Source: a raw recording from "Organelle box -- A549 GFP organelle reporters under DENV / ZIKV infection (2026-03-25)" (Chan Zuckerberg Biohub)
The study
Live human lung adenocarcinoma A549 cells, each well carrying one GFP-tagged organelle marker (NPM1, H2BC21, ACTB, SLC3A2 or G3BP1), were imaged in 3D every 6 hours on a spinning-disk confocal, in two uninfected wells, a Dengue virus well and a Zika virus well.

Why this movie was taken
It is one of many fields in a systematic collection, not chosen for what it shows; with this marker there are 9 Zika, 9 Dengue and 16 uninfected fields. Virus was added to this well a few hours before filming; the exact delay and dose are not given. Left panel: GFP-tagged H2BC21, a chromatin marker, as a maximum projection that may not span the whole cell depth, shown with gamma 0.7; the brightest parts can saturate. Right panel: the same field in label-free phase reconstructed from brightfield, one plane. There are 4 frames, at 0, 6, 12 and 18 h after the first; 0.353 µm per pixel. No channel reports which cells are infected. Cells can move, divide or detach unseen between frames. There is no correction for bleaching, drift or focus. Fields of one well may overlap and are not independent replicates.

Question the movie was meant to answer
Do the chromatin, the nuclei and the cells' number and appearance change over 18 h in a well given Zika virus, and if so, how?

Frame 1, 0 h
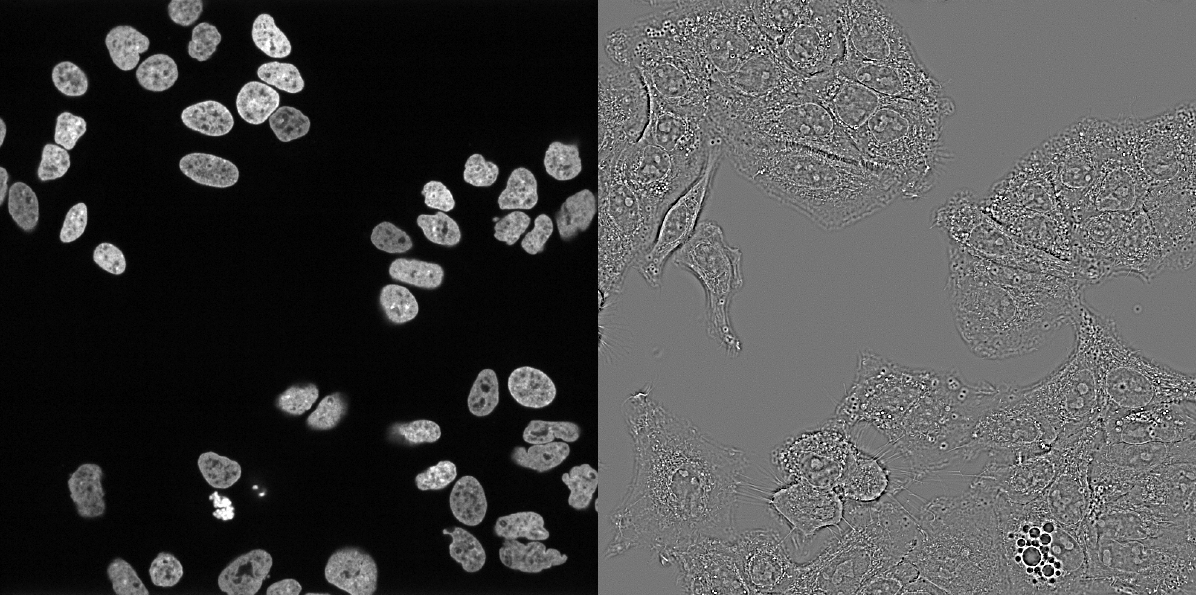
These A549 lung adenocarcinoma cells carry GFP on H2BC21, a core histone H2B packed into nucleosomes, so the signal maps chromatin. Dense chromatin is bright, while nucleoli exclude the histone and leave dark holes. Zika virus copies its RNA on ER membranes in the cytoplasm, so any chromatin change would probably be indirect, through stress, nuclear deformation, cell-cycle disturbance or death. In other work, Zika can drive ER-derived vacuolization and death [PMC6971992], and in A549 its replication sites gather on one side of the nucleus [PMC13288479]; yet A549 cells with intact RIG-I kept their confluency for 6 days after low-dose infection [PMC7349056]. The experiment can test for such outcomes but cannot say which cells are infected.

Now, a few hours after virus addition, most cells look alive and attached. They form flat, cohesive islands with thin spreading margins around open substrate, and most of the roughly 45 to 50 nuclei are in interphase, with mottled chromatin and clear nucleolar gaps. Several nuclei are lobed or notched, but A549 nuclei are often irregular, so this is a baseline rather than evidence of infection.

One cell in a compact trio holds very bright, clumped chromatin. Two small bright fragments lie in the third cell, which shows no nucleus of its own, so these two may be sisters of a division, regular or faulty, with part of the chromatin outside the imaged depth; apoptotic breakup is the alternative. In the lower island, a cluster of round, refractile bodies lacks H2B signal and lies against an intact interphase nucleus with nucleoli, so it is more likely lipid or vacuoles in or on a living cell than remnants of a dead one.

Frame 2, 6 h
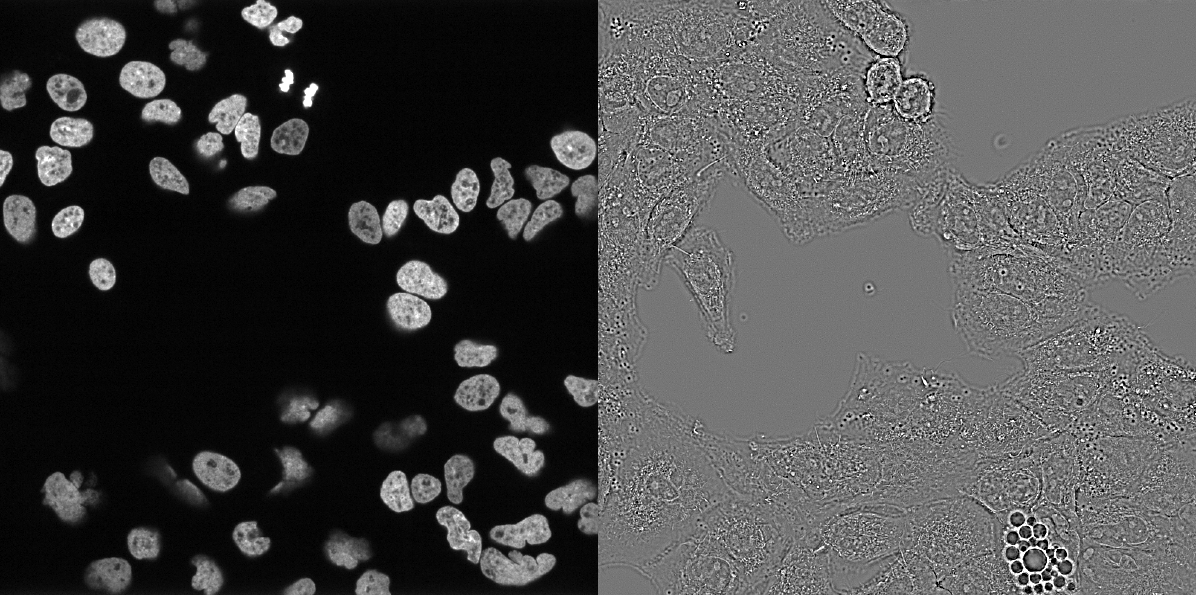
The culture is still proliferating and spreading, with no sign of widespread cell death. At the edge of the upper island, two rounded cells sit side by side, each holding a compact, very bright H2B bar: sister chromatids have separated, and the cell is in late anaphase or telophase. The islands have pushed into open substrate and joined, probably through lamellipodial spreading and division, so cell-free area falls from about 29% to 23% of the field. The compact trio has flattened.

The trio's bright clump and fragments are gone. Dim, distorted interphase nuclei now lie on both flanks and a notched one below, which makes mitosis with later decondensation more likely than apoptosis, although a dead cell could have detached.

Nuclear deformation is already under way. In the lower left, a nucleus that was mildly irregular has put out several rounded buds on one side, and its outline has become clearly less convex. Other nuclei in the lower island look deeply lobed or notched. Crowding, imperfect division or viral ER remodelling could each do this, and several nuclei are blurred by focus, so infection cannot be inferred. The refractile cluster has nearly doubled, from about 300 to at least 560 µm², and the adjoining nucleus now curves around it. Growth favours accumulating lipid or swelling vacuoles over debris, and contact with the bodies is probably what bends this nucleus.

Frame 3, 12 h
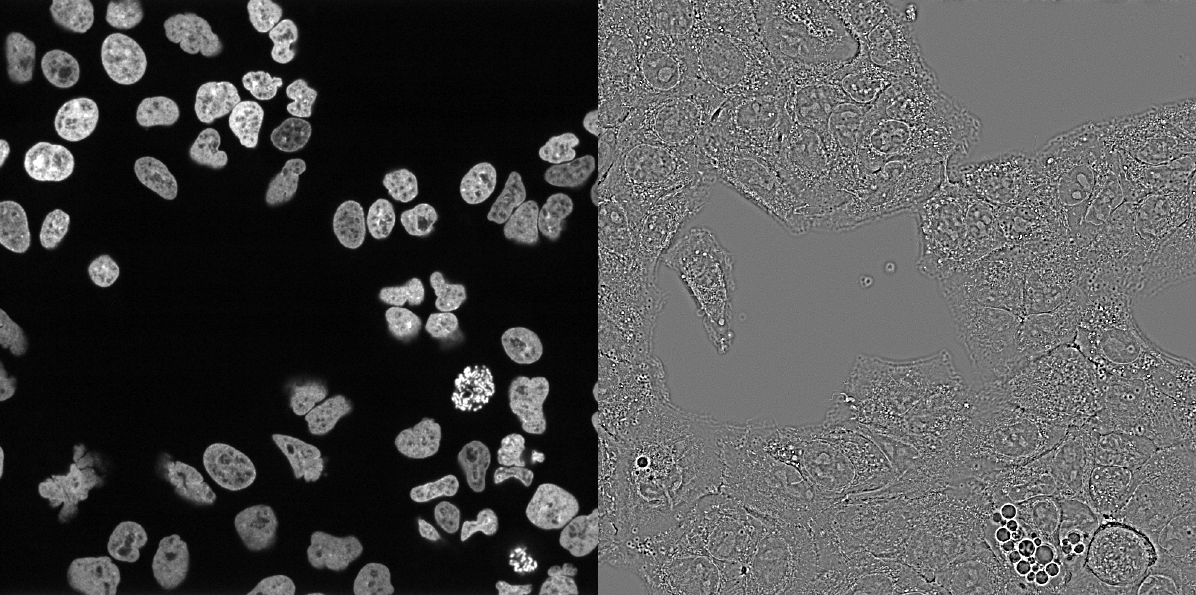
The culture is still cycling, so any infection has not visibly stopped division. Two neighbouring nuclei at the gap's right margin have apparently become four smaller ones; probably both cells divided, perhaps as sisters sharing cycle timing. The earlier telophase pair seems to have re-entered interphase: two lobed nuclei with decondensed H2B lie nearby in flattened cells. Two more cells are entering mitosis, with H2B packed into bright separate threads or clumps. The larger figure, in a cell that is still flat, fits late prophase or prometaphase; the smaller sits in a fully rounded cell, favouring prometaphase over apoptosis.

Visible nuclei rise from about 60 to 70, though border crossing contributes. In the lower island, two misshapen nuclei lie close together: one has a bright chromatin fragment beside it, probably a micronucleus from missegregation, and the other is bent into a crescent over a rounded mass of granular cytoplasm. The budded nucleus in the lower left is now sharp and more deeply lobed, so its distortion is real and advancing, beside new refractile bodies. None of this is specific to Zika. The older refractile cluster has split into two groups, each against its own nucleus, with no net growth. Its host cell may have divided and shared the bodies out, though they could also have been rearranged or passed out of the plane.

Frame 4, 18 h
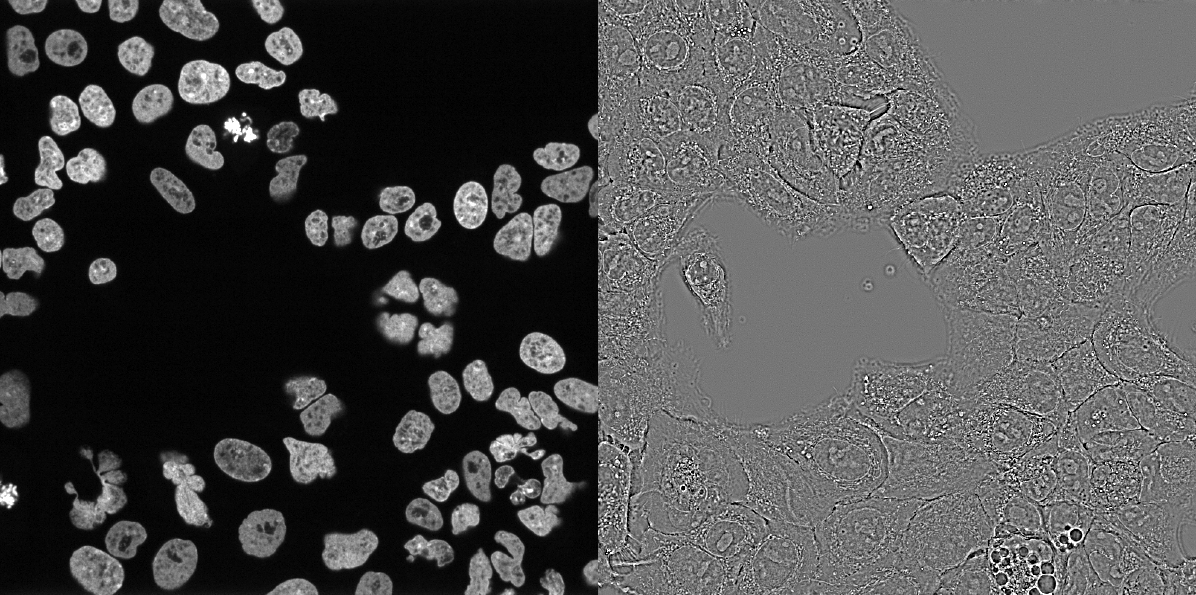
The culture keeps dividing while some nuclei become severely misshapen. The large prophase or prometaphase figure is gone and two smooth interphase nuclei lie at its site, so that cell probably completed mitosis. The smaller figure is gone too, and a C-shaped interphase nucleus lies near its place, so its outcome is unclear. In the upper island, two large, H2B-bright nuclei have apparently become four smaller ones. A new mitosis-like figure of bright clumps sits in a cell cut by the left border. Visible nuclei reach about 75 to 80, and the central gap shrinks by about 15%, while the upper free margin has stopped gaining ground.

Near the upper gap margin, a pear-shaped nucleus has apparently become very bright, irregular clumps: two main masses with stray pieces. The cell has turned angular and a cleft has opened beside it, but it is not blebbing, so disordered, perhaps multipolar, mitosis is at least as likely as apoptosis.

In the lower left, the ragged nucleus now forms an open C, with lobes joined by thin bridges, around a dense patch of granules and small round bodies; its neighbour has become a chain of buds. In the lower right, the crescent nucleus has apparently broken into rounded pieces about a granular mass, and the one beside it is fan-lobed. Perinuclear material could be pressing into them. Zika replication sites do collect beside the nucleus in A549 in other work [PMC13288479], but so do ordinary organelles, and missegregation could also explain this. The two refractile groups persist in separate cells. Without an infection marker, Zika cannot be assigned as the cause.

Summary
A549 cells package DNA into nucleosomes containing H2BC21-GFP, so the signal reports nuclear shape and the condensation of chromatin for mitosis or death. Zika replicates in the cytoplasm, so any effect on chromatin would probably be indirect. At 0 h, cells formed flat islands around open substrate, with roughly 45 to 50 mostly interphase nuclei and one cell with bright, clumped chromatin. By 6 h the islands had spread and joined, one cell was in late anaphase or telophase, and a lower-left nucleus had begun to bud. By 12 h the telophase cell's probable daughters had decondensed H2B, two nuclei at the gap margin had apparently become four, and two further cells held condensed, mitosis-like chromatin. By 18 h the larger of these figures had given way to smooth interphase nuclei, two new condensed figures had appeared, and about 75 to 80 nuclei were visible. Cell-free area fell from about 29% to 17% of the field. Meanwhile, some nuclei in the lower islands became lobed, budded or fragmented, while most stayed smooth. A cluster of refractile bodies without H2B nearly doubled in area by 6 h, then split between two nuclei.

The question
Partly answered. Visible nuclei rose by about 60%, through division plus some border crossing and focus change, and the cells became more confluent. Mitotic-like chromatin appears in every frame, although the 0 h clump and the irregular clumps at 18 h could also be apoptotic. Most interphase chromatin kept its mottled texture and nucleolar gaps, so there was no uniform change. Severe deformation affected a minority, was visible from 6 h and was clearest at 18 h. There was no widespread rounding or loss, though isolated deaths could be missed. Uninfected fields warn against blaming Zika. At 18 h, 12 to 28% of nuclei in three uninfected fields had clearly notched or lobed outlines, against 23 to 31% in this and two other fields of the Zika well: a small, overlapping difference. Visible nuclei grew about 1.9-fold in the three uninfected fields and 1.4 to 1.7-fold in the Zika fields, but the Zika fields began denser and all come from one well. Infected cells are unmarked, so this movie attributes nothing to Zika.

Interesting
1. One nucleus in the lower left went from mildly irregular at 0 h to budded at 6 h, ragged at 12 h and an open, finger-lobed C at 18 h, while its cell stayed large and flat. Its outline lost convexity at every step (area over convex area 0.95, 0.87, 0.79, 0.67), and by 18 h it wrapped around a dense granular patch. In A549, Zika replication sites cluster on one side of the nucleus [PMC13288479], so such a mass may be indenting it, or a failed mitosis may have gone unseen. The stepwise deformation is fairly certain, the cause is not. Test with ER, lamin and NS3 staining, plus imaging every 10 minutes.

2. Two adjacent nuclei at the gap margin persisted from 0 to 6 h, apparently became four by 12 h, and the four were irregular by 18 h. Sisters may share cycle timing, with nuclear shape altered after division. The doubling is fairly certain, kinship is a guess. Test with lineage tracking and a FUCCI reporter.

3. A cell left almost isolated in the gap kept one small nucleus (about 110 µm², against a median near 150) and moved only about 6 µm, while its neighbours divided. At 18 h its nucleus had shrunk to about 90 µm² and its body had drawn in around it. It could be quiescent, senescent, slow-cycling or starting to detach; confidence is low from one cell. Test with EdU, p21 and viral antigen staining, comparing isolated cells across wells.

